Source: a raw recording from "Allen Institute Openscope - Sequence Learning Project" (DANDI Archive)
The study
Head-fixed mice on a running wheel passively view three 2 s greyscale natural movie clips (A, B, C) while two-photon microscopy images four visual cortical areas at two depths each. Random-order sessions come before and after training on A-B-C. The project asks whether cortical neurons come to predict a learned sequence, and whether this is common to several areas.

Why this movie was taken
It is one routine excerpt of many, not chosen for its content, from a random-order session after three training sessions, 69 min in. Awake male mouse 684475, 109 days old, Cux2-CreERT2;Camk2a-tTA;Ai93(TITL-GCaMP6f); lateromedial visual cortex (LM), 270 µm deep. GCaMP6f in upper-layer excitatory neurons brightens when a cell fires. Left: fluorescence, fixed contrast. Right: dF/F against each pixel's clip median, black 0% to white +19%; flickering speckle is noise. 142 frames, about 0.42 s apart, each averaging 4 raw frames; 1.19 µm per pixel; motion-corrected, smoothed, no bleaching correction. Recorded running speed 0 throughout. Onsets (s): A 2.8, 4.8, 10.8, 38.8, 50.8, 52.8, 58.8; B 12.8, 14.8, 16.8, 24.8, 42.8, 46.8, 48.8; C -1.2, 18.8, 20.8, 22.8, 26.8, 28.8, 30.8, 34.8, 40.8, 44.8, 56.8; grey 0.8, 6.8, 8.8, 32.8, 36.8, 54.8.

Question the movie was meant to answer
Does fluorescence in this LM field change over the minute, where and when, and is any change related to the clips or grey screen?

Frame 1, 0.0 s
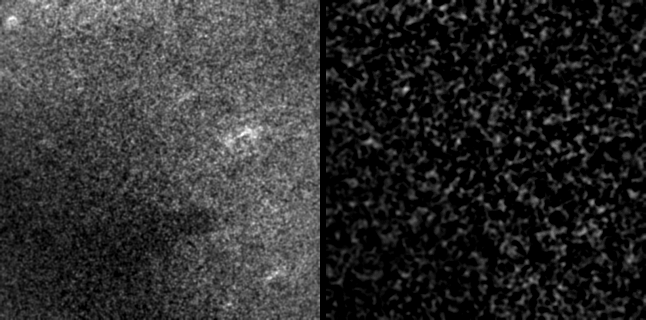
This is a patch of lateromedial visual cortex in an awake, stationary mouse, where excitatory neurons receive visual input largely through primary visual cortex, along with thalamic and feedback input. When one of these neurons fires, calcium enters through voltage-gated channels, binds GCaMP6f and brightens the cell; fluorescence then falls over hundreds of milliseconds as calcium is pumped out. Each 0.42 s frame therefore reports recent spiking rather than single spikes, and weak firing may go undetected. At 270 µm, the plane probably lies in deep layer 2/3, among somata and a dense felt of dendrites and axons.

The experiment asks whether these cells respond to particular clips, to grey, or to departures from the trained A-B-C order, now shuffled.

The mouse is about 1.2 s into clip C. Only a few structures stand out from diffuse neuropil fluorescence: an elongated bright patch right of centre, perhaps a soma with processes, and a small compact one near a corner. Their brightness may reflect high GCaMP content as much as firing, because dF/F shows only scattered speckle and no cell-shaped rise there. The broad dark zone is probably shadowed by an overlying blood vessel, so silence there would be weak evidence of inactivity. No clear response to C is detectable yet.

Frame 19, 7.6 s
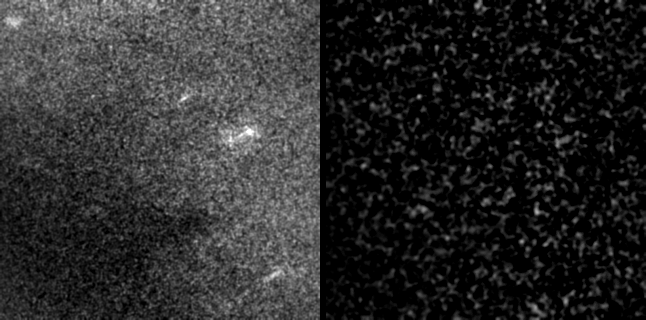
No cell in this patch fires strongly enough to be picked out as the mouse passes from clip C through grey, two consecutive showings of A, and into grey again. The dF/F speckle is somewhat denser 1 s into the first A than half a second into the preceding grey, but it thins again during the repeat of A. This reflects a field-wide brightness change of only about 2%, and it forms no soma or dendrite, so weak neuropil activity, small brain movement and noise all remain possible.

The elongated structure right of centre stays bright throughout, and two thin streaks, probably dendrites or axons, sharpen and fade without a matching dF/F rise. Slight movement through the focal plane would explain that better than calcium entry.

In other recordings, upper-layer excitatory cells fire sparsely, and rest tends to lower response gain in primary visual cortex, although the sign of that effect varies among higher visual areas, where coding is also less reliable at rest [PMC8967903]. A quiet field is therefore plausible here, though single spikes could be missed. The repeated A evokes no detectable surprise or adaptation signal.

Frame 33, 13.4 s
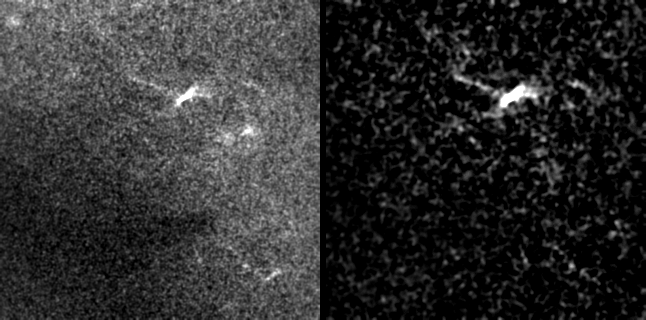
Calcium has risen sharply in one neuron's branching process, the first clear activity in this patch. At 12.6 s, as A ended, the site of the upper faint streak was still at baseline. Its core brightens at 13.0 s, just after B begins, and by 13.4 s, 0.6 s into B, it exceeds the +19% ceiling over a longer stretch, with a thin branch extending from it.

This is probably a dendrite, or the edge of a soma with its dendrites, filled with calcium by a burst of spikes that spread back into the branches. A local dendritic spike could look similar. The neighbouring patch changes shape slightly, so a small focal shift may contribute, but a build-up over two frames and connected branches brightening together, without a matching field-wide change, favour real activity.

The timing fits a visual response to B, but one trial cannot separate this from spontaneous firing. A-to-B is the trained order, so surprise is not needed to explain it; the B repeats at 14.8 and 16.8 s will test the link.

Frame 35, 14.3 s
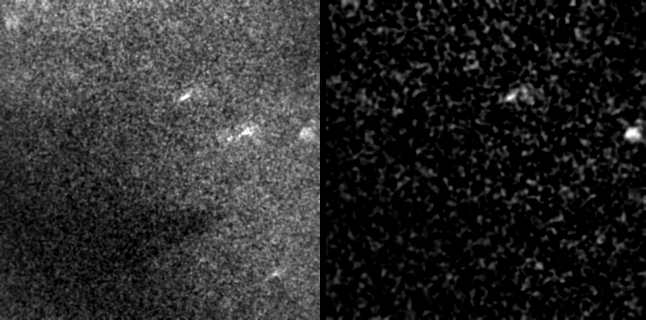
The first neuron's calcium is already falling, while a second cell has become active near the field edge. The bright process keeps only a short core above baseline at 13.9 s, and this dims further by 14.3 s, a decay over hundreds of milliseconds that fits calcium extrusion and GCaMP6f unbinding after a brief burst.

The thin branch was gone within one frame. Thin dendrites clear calcium fast because they have much membrane for their volume, but other fine processes that had sharpened at 13.4 s vanished with it. A focal shift therefore probably contributed more to that peak than I credited, although the persisting core still supports real firing.

The new signal is compact, rounded and roughly cell-body sized, so it is probably a soma that has just fired. It appears between 13.9 and 14.3 s, about 1.5 s into B and nearly a second after the first event. The two cells could follow different moments of the clip, or fire independently of it.

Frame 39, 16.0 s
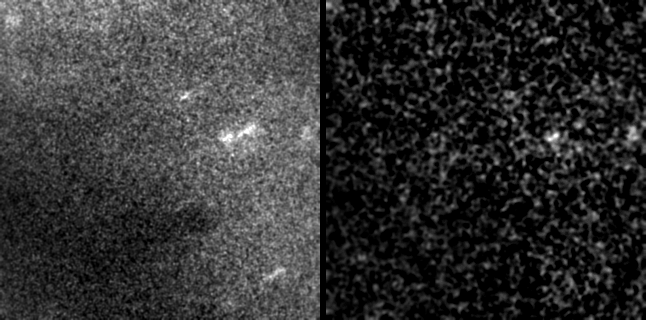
Both active cells have returned close to baseline, and the B repeat at 14.8 s gives the first test of whether B drove them. The process that peaked 0.6 s into the first B stays near baseline from 0.3 to 1.2 s into the repeat. It is therefore not a reliable B response; adaptation, trial-to-trial variability or spontaneous firing could explain the difference.

The edge cell's calcium fell within one or two frames of 14.3 s, as expected after brief firing. It rises again at 16.0 s, weakly, 1.2 s into the repeat, close to the phase at which it first appeared. That hints at tuning to a moment in B, but one faint frame is little evidence.

One end of the elongated structure also brightens as its outline changes, so refocusing competes with calcium entry there. Diffuse dF/F is denser from 15.6 s, especially around these cells, perhaps from weak neuropil activity or the same slight movement.

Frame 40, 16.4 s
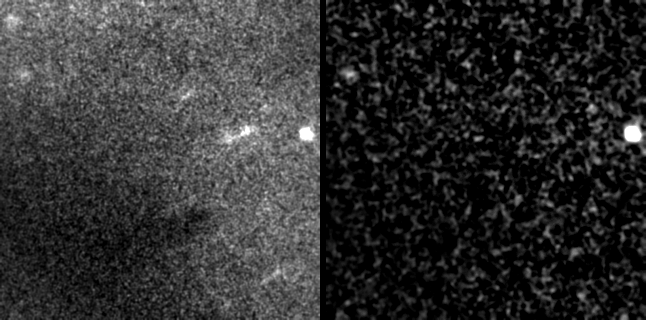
The edge cell now fires strongly, most likely in a burst. Its calcium climbs from the faint rise at 16.0 s to well past the +19% ceiling in one frame, filling a compact, soma-sized body that stands out in raw fluorescence too. A focal shift is a poor explanation, because neighbouring structures show no matching gain; one end of the elongated structure dims while the edge cell brightens, so its rise at 16.0 s was probably refocusing or noise.

The timing strengthens the hint of tuning: this is 1.6 s into the second B, and the cell's first event came about 1.5 s into the first. It may be driven by a feature late in the clip. The larger response could reflect trial-to-trial variability or B following B against the trained order, but two trials cannot tell. The third B tests this near 18.3 s.

A second, much weaker soma-like spot brightens near the opposite edge, possibly another cell firing a few spikes.

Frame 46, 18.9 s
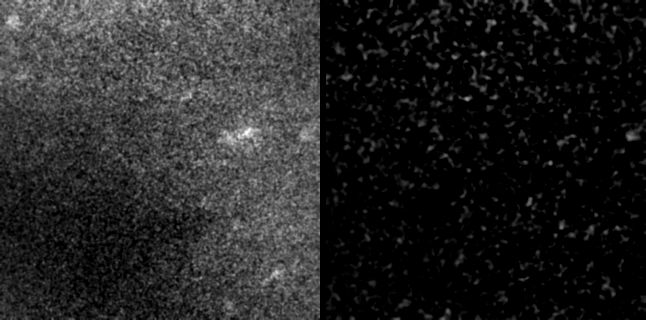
The edge cell passes the third-B test. Its calcium drains from the 16.4 s burst over more than a second to a small remnant at 17.7 and 18.1 s, then passes the +19% ceiling again at 18.5 s, 1.7 s into B. Firing late in all three Bs makes tuning to a late feature of the clip more likely than chance. The rise precedes the next onset, so it is not a response to the transition; anticipation of C, which follows B in training, is possible but not needed.

The weaker soma-like spot near the opposite edge also keeps a fading remnant after 16.4 s and brightens again at 18.5 s, more strongly than before, so a second cell probably shares this preference.

Both dim sharply by 18.9 s, although each keeps a few per cent above its surroundings. The edge cell's fall is faster than its previous decay. Less calcium to clear could explain part of this, but fluorescence also drops by about 1% across the field and a thin streak blurs, so slight movement probably sharpened both the peak and the fall.

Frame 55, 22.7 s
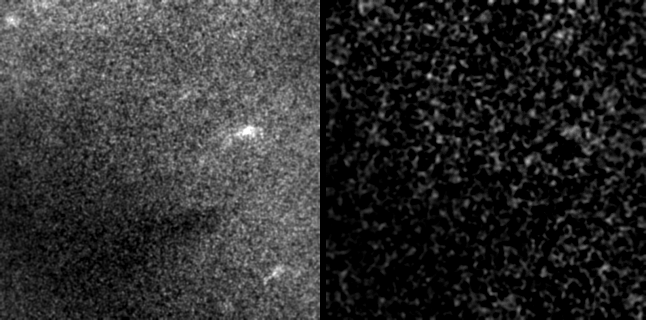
The edge cell goes quiet through two showings of C, which supports a preference for B. A faint soma-sized remnant of its last calcium rise persists to 19.3 s and is gone by 20.2 s, the tail expected as a burst is cleared over about a second. The cell stays at baseline 1.4 s into the first C and 1.9 s into the second, when a burst like those late in B should still leave a trace.

The soma-like spot near the opposite edge, the second cell I linked to B, brightens at 21.4 s in both fluorescence and dF/F, then is back near baseline by 21.9 s. That is probably a brief firing episode 0.6 s into the second C, although so quick a fall leaves room for movement. It has no match at that phase of the first C, so the cell's link to late B is either not exclusive or not yet secure.

Diffuse dF/F is denser by 22.7 s, perhaps from weak neuropil activity, but adjacent gain and loss at the elongated structure suggest slight movement contributes.

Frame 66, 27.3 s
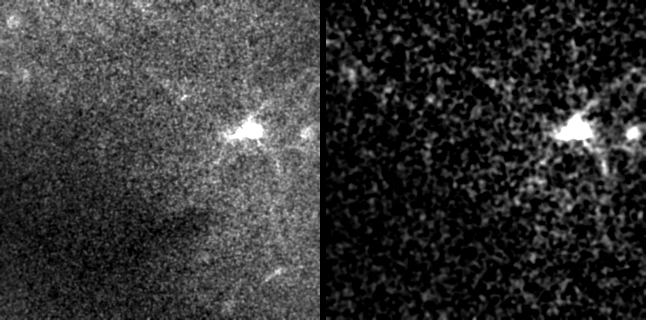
The elongated structure is now clearly a neuron firing strongly. Its calcium is at baseline at 26.5 s, past the +19% ceiling at 26.9 s, just as B gives way to C, and still stronger at 27.3 s, filling a triangular, probably pyramidal soma and several radiating dendrites, as expected if a burst of spikes spreads back into the branches. Slight refocusing may sharpen the branches, but the separate streaks show no comparable gain. The small rises in the same cell between 22.7 and 25.6 s could be weak firing or movement.

The burst starts within about 0.1 s of C onset, so the end of B may have driven it as readily as the new clip. The same trained B-to-C transition at 18.8 s evoked none, so it is not a reliable response to that order.

The two late-B cells join in. The soma near the opposite edge fires at 26.5 s, 1.7 s into the fourth B, and the edge soma brightens faintly at 26.9 s and passes the ceiling at 27.3 s, in the same place as its earlier bursts. Its peak is later this time, 0.5 s into C, but it follows B for the fourth time out of four, and the pair's preference for late B looks stronger.

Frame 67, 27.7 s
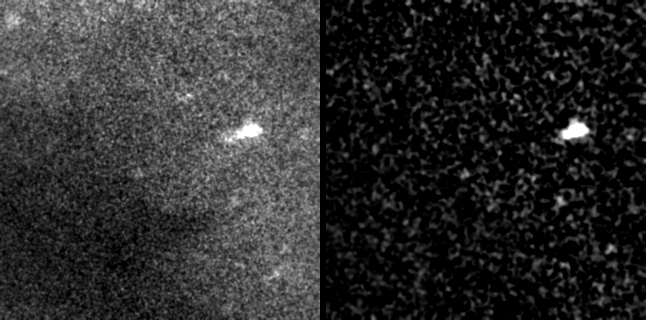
The pyramidal neuron's soma remains loaded with calcium 0.9 s into C, while its branches have already returned to baseline. The cell body stays past the +19% ceiling and bright in raw fluorescence, but its active outline has shrunk from a triangle to a smaller core, and the radiating dendrites are gone within one frame. Thin branches do clear calcium faster than a soma, as their surface is large for their volume. Because the soma is still clipped, its calcium could be falling already or be sustained by further spikes.

The edge soma beside it also drops from the ceiling to a small remnant in one frame, quick for GCaMP6f alone, yet much as it did after its third-B burst. Diffuse dF/F thins and a separate streak that was sharp at 27.3 s blurs, so slight movement probably exaggerated the branches and the edge cell's peak. The edge cell's faint rise at 26.9 s and its remnant now support some real firing, and the pyramidal soma's persistence supports a real burst.

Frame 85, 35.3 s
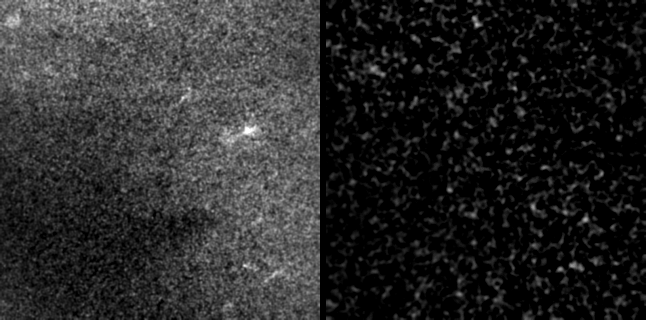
The pyramidal neuron clears the calcium from its burst and does not fire strongly again, although C keeps returning. Its soma is past the ceiling at 27.7 s, shrinks to a dimmer core by 29.0 s, leaves a thin remnant at 30.3 s and is at baseline by 31.5 s. That decline, over more than a second and far slower than in the branches, fits a loaded cell body emptying through pumps and exchangers, and supports a real burst over a brief focal shift. The thin remnant could also include a few late spikes or refocusing.

The cell shows no burst early in the third consecutive C or in C after grey. Spontaneous firing, or drive dependent on internal state, now looks likelier than tuning to C.

The two late-B cells stay quiet through these Cs, as their preference predicts, and grey evokes no obvious response. A third soma, near another edge, rises weakly at 31.1 s and again from 31.9 to 32.4 s, during the third C. A few spikes in a cell partly out of focus would fit, but it vanishes between the two, so movement shapes the signal. Fine processes still sharpen and fade without matching dF/F rises.

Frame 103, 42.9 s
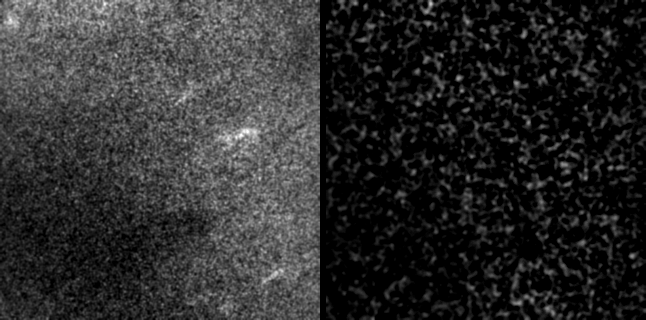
Most of this patch stays quiet from the end of C through grey, A and C again, but two small sources probably fire. Between the shadowed zone and the small bright corner structure, a soma-sized haze appears at 35.3 s, is strongest at 35.7 s, 0.9 s into C, and is gone by 36.6 s. A rise and fall over about a second, in dF/F and raw fluorescence together, fits a few spikes in a soma slightly out of focus.

Late in A, a compact soma at the margin of the shadowed zone brightens modestly at 39.9 and 40.3 s, 1.1 to 1.5 s into the clip, and is gone by 40.8 s. Three earlier As evoked nothing there, so it is not a reliable response to A, and brief refocusing remains possible.

Diffuse dF/F is sparse at 36.6 and 37.8 s, then denser from 39.1 s, 0.3 s into A, a field-wide rise of about 2% that afterwards fluctuates. Visually driven neuropil could contribute, but the thinning began before grey, so slow changes in arousal, blood flow or focus fit as well.

The pyramidal neuron changes outline without a matching dF/F rise, which suggests movement. B has only just begun, too early to test the edge cells' late-B preference.

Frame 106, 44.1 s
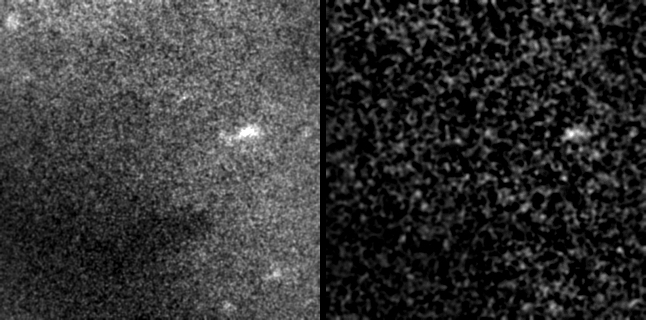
The pyramidal neuron fires a second strong burst, now early in B. Its calcium jumps from baseline at 42.9 s to past the +19% ceiling at 43.3 s, 0.5 s into the clip, filling the soma and faintly one process. The soma shrinks to a smaller core by 43.7 s and a dim remnant by 44.1 s. This progressive fall fits extrusion after a brief burst, probably smaller than the earlier one, which stayed at the ceiling longer.

The earlier burst was already under way within about 0.1 s of C onset, so neither the clip nor the delay is shared, and tuning to C looks still less likely. The small rise at 25.2 s, 0.4 s into another B after C, is weak evidence, because the cell had been slightly raised before that clip. Spontaneous firing or state-dependent input could explain both bursts; B at 46.8 s, again after C, will help test any link to this transition.

The soma near another edge that rose weakly around 31 to 32 s brightens at 43.3 s and leaves a fainter trace to 44.1 s, so weak firing is plausible, with refocusing hard to exclude. The edge cells' late-B phase is still to come.

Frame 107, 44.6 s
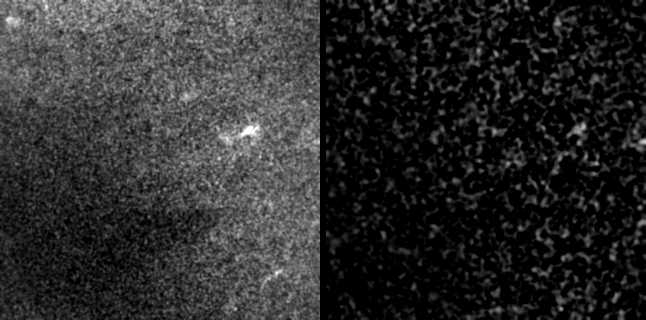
The pyramidal neuron goes on clearing calcium from its early-B burst. Its soma dims from a broad remnant to a smaller, fainter patch that is still just above baseline 1.8 s into the clip. In raw fluorescence the cell looks sharper while dF/F falls, and a separate thin process sharpens too, so slight refocusing, not renewed firing, probably explains its crisper outline.

The late-B phase has now arrived without a clear burst in either late-B cell; the edge soma is at most a few per cent above its surroundings. A small, border-cut spot does brighten near it, but about 18 µm from the soma's centre, beyond its outline. It lasts one frame and shows no clear soma in raw fluorescence, so it could be weak firing in another cell mostly outside the field, or movement at the margin. The late-B preference is therefore not absolute. Trial-to-trial variability, adaptation or a change in arousal or focus could all account for the missing response, and B at 46.8 s offers another test.

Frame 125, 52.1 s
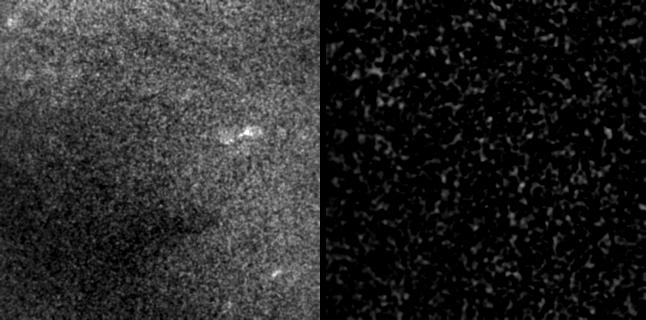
The edge soma returns as a late-B responder. After missing the B at 42.8 s, it shows a faint, soma-sized haze at 48.3 s, 1.5 s into the next B, and then bursts in the one after: it is at baseline at 50.0 s, past the ceiling at 50.4 s, 1.6 s into the clip, and stays there through 51.3 s. The burst begins before A replaces B, so it is not a response to A, although its length suggests spikes continued past the change. Its calcium falls to a remnant at 51.7 s and to baseline by 52.1 s. The cell's partner near the opposite edge does not join it this time.

The soma near another edge that rose weakly earlier now fires strongly during C: bright at 45.8 s, strongest at 46.2 s, 1.4 s into the clip, then fading unevenly, with a second small rise at 47.5 s, to near baseline after 48.3 s. That persistence suggests several spikes, perhaps in more than one episode.

The pyramidal neuron shows no comparable burst in either B, including 0.8 s into the second, so its early-B burst was not a reliable response.

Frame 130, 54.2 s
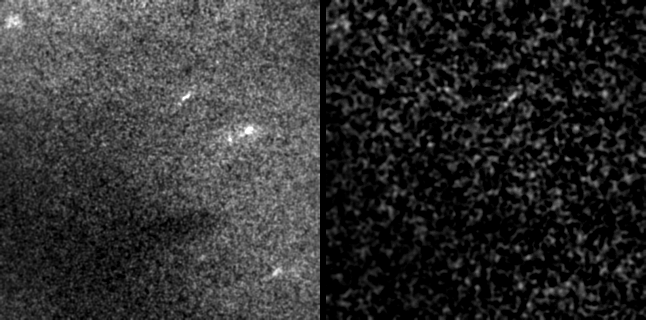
The small bright cell in the field corner flashes around the change from one A to the next. It is at its usual level at 52.5 s, exceeds the +19% ceiling across a rounded, soma-sized body at 53.0 s, just 0.2 s into the repeat, and is back at that level by 53.4 s. A brief firing episode is possible, and drive from the end of the first A is then at least as plausible as a response to the repeat. The collapse within one frame is quick for GCaMP6f after so large a rise, however, and diffuse dF/F thickens in the same frame, so movement may have made or exaggerated the event. No other structure gains comparably. One such frame cannot show tuning or surprise at repetition.

The upper process, which peaked early in B at 13.4 s, sharpens gradually but rises in dF/F only weakly, at 54.2 s, 1.4 s into A. Refocusing probably explains most of this, though weak calcium entry is possible. The pyramidal neuron shows no burst.

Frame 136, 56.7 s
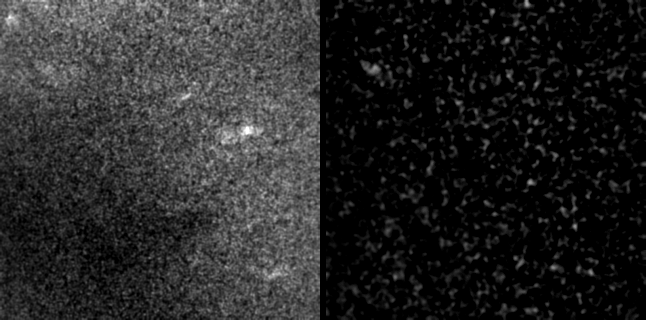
A neuron between the shadowed zone and the small bright corner structure fires during grey, the clearest activity here without a movie on screen. Its calcium is at baseline at 55.1 s, 0.3 s after A gives way to grey, rises at 55.5 s, peaks at 55.9 s and is still fading at 56.7 s, just before C. A matching faint haze in raw fluorescence and persistence over four frames favour a burst, or several spikes, in a soma slightly out of focus. Its changing outline suggests movement also shapes the signal.

The delay allows a response to A's offset or to grey itself, but earlier greys evoked no response there, and the same soma rose about as long, more weakly, during C at 35.3 to 36.1 s. Spontaneous firing is therefore at least as plausible.

The upper process loses its weak dF/F rise by 54.6 s as diffuse dF/F thins, which strengthens the refocusing explanation. A tiny spot near the opposite corner appears only at 55.9 s, too briefly to call firing. The pyramidal neuron shows no burst.

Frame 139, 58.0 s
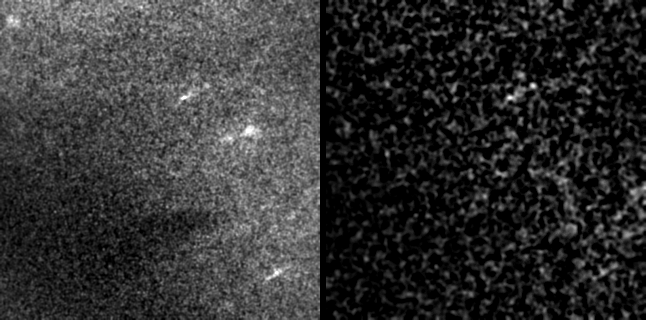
Fluorescence rises across much of this patch during C, a field-wide change rather than a burst in one cell. Diffuse dF/F is sparse at 57.2 s, thickens at 57.6 s and is densest at 58.0 s, 1.2 s into the clip, about 2% above 57.2 s and most strongly on the side away from the shadowed zone. Many axons and dendrites taking up a little calcium together, through visual drive or a shift in arousal, could produce this; neuropil responses to gratings in V1 are more reliable than those of nearby cells [PMC5519560]. Most earlier Cs brought a smaller rise of about half a per cent at a similar phase, as did As and Bs, so part of it may follow clip onset. Some of that shared rise could be stray screen light, as it reaches even the vessel shadow.

Slight movement is another rival. The upper process almost disappears at 57.6 s, then returns sharply with two small dF/F spots, while a separate streak near the opposite corner also sharpens. Refocusing may explain much of that, although some calcium entry is possible.

The neuron that fired during grey has cleared its calcium by 57.2 s, and the pyramidal neuron shows no burst.

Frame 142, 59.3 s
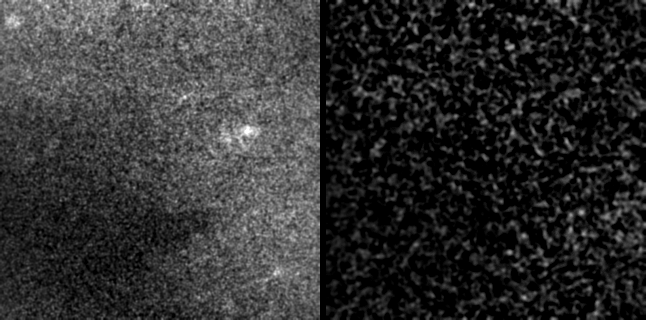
The upper process flares late in C, with calcium entry and movement through the focal plane both plausible. Its core brightens at 58.0 s, passes the +19% ceiling along a short segment at 58.4 s, 1.6 s into the clip, is barely raised at 58.8 s and is at baseline by 59.3 s. A rise and fall over three frames could be a brief calcium transient in a thin process. The adjoining bright spot moves from one side of the segment to the other, however, as expected if a slanted dendrite or axon crosses the plane at a changing depth. The event at 13.4 s was about twice as large and took more than a second to fade, so it remains the better case for firing; this one is a second, uncertain example and comes in another clip.

The field-wide rise has already thinned by 58.4 s, while C is still playing, so it was not a sustained clip response. Diffuse dF/F thickens slightly at 59.3 s, 0.5 s into A, without a distinct cell. The pyramidal neuron changes outline but shows no burst.

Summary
This LM patch behaves as a sparse code: most GCaMP6f-expressing neurons stay near baseline while a few fire brief bursts. Each burst lets in calcium that is then cleared over roughly a second. Until 12.6 s no cell responds clearly. A branching process rises at 13.0 s, peaks at 13.4 s and fades over more than a second. A soma at the edge fires late in B at 14.3, 16.4 and 18.5 s, just after the fourth B at 27.3 s, weakly at 48.3 s and strongly from 50.4 to 51.3 s. A second soma, near the opposite edge, joins it at 16.4, 18.5 and 26.5 s, but also flashes in C at 21.4 s. The probable pyramidal neuron bursts from 26.9 s, as B gives way to C, and its soma stays loaded until about 30 s; it bursts again at 43.3 s, early in B. A soma near another edge rises weakly around 31–32 and 43.3 s and fires strongly in C, peaking at 46.2 s. A soma beside the shadowed zone rises weakly in C at 35.3–36.1 s and more strongly in grey at 55.5–56.7 s. Slight focal movement complicates many small signals.

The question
Partly answered. Fluorescence does change, mainly in single somata. The best clip link is late B: the edge soma bursts late in, or just after, five of seven Bs and rises weakly in a sixth; the B at 42.8 s gave no clear response. No burst there begins in A or grey, and the only one peaking in C directly follows B. The opposite-edge soma fires late in three of the seven. The pyramidal neuron did not respond reliably to any clip, and no response to grey repeated. The whole field also brightens by about half a per cent, peaking near 1 s into a clip, in 21 of 23 clips but only one of six greys. This could be visually driven neuropil, but it reaches even the vessel shadow, so stray screen light may contribute. One minute cannot show sequence prediction or surprise.

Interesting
1. The edge soma's bursts appear 1.5–1.7 s into B on four trials and peak about 2.5 s after onset on a fifth, never at onset. It could detect a late visual feature, or reflect slow recurrent build-up. In two earlier recordings of nearly the same field, a cell at the opposite-edge soma's position again fires late in B, on about half the trials, so that preference may last across days. Fairly sure of the timing, unsure of the cause. Present B's last half-second alone, or B with its segments reordered, over many trials.

2. At the end of the fourth B, the opposite-edge soma, the pyramidal neuron and the edge soma become active within about 0.8 s (26.5, 26.9 and 27.3 s). Shared late-B drive or a brief rise in local excitability could explain this; so could coincidence, as the pyramidal neuron is silent in the other late Bs. Low confidence. Compare trial-by-trial coactivity with shuffled trials across the session, alongside pupil size.

3. After this burst, the pyramidal neuron's branches return to baseline by 27.7 s while its soma stays loaded for over a second. Faster clearance in thin dendrites, or calcium entry restricted mainly to the soma, could contribute. The soma's decay is fairly certain; the dendritic difference is not, because movement may have shaped the branches. Fast volumetric imaging with a calcium-insensitive reference dye would separate these.

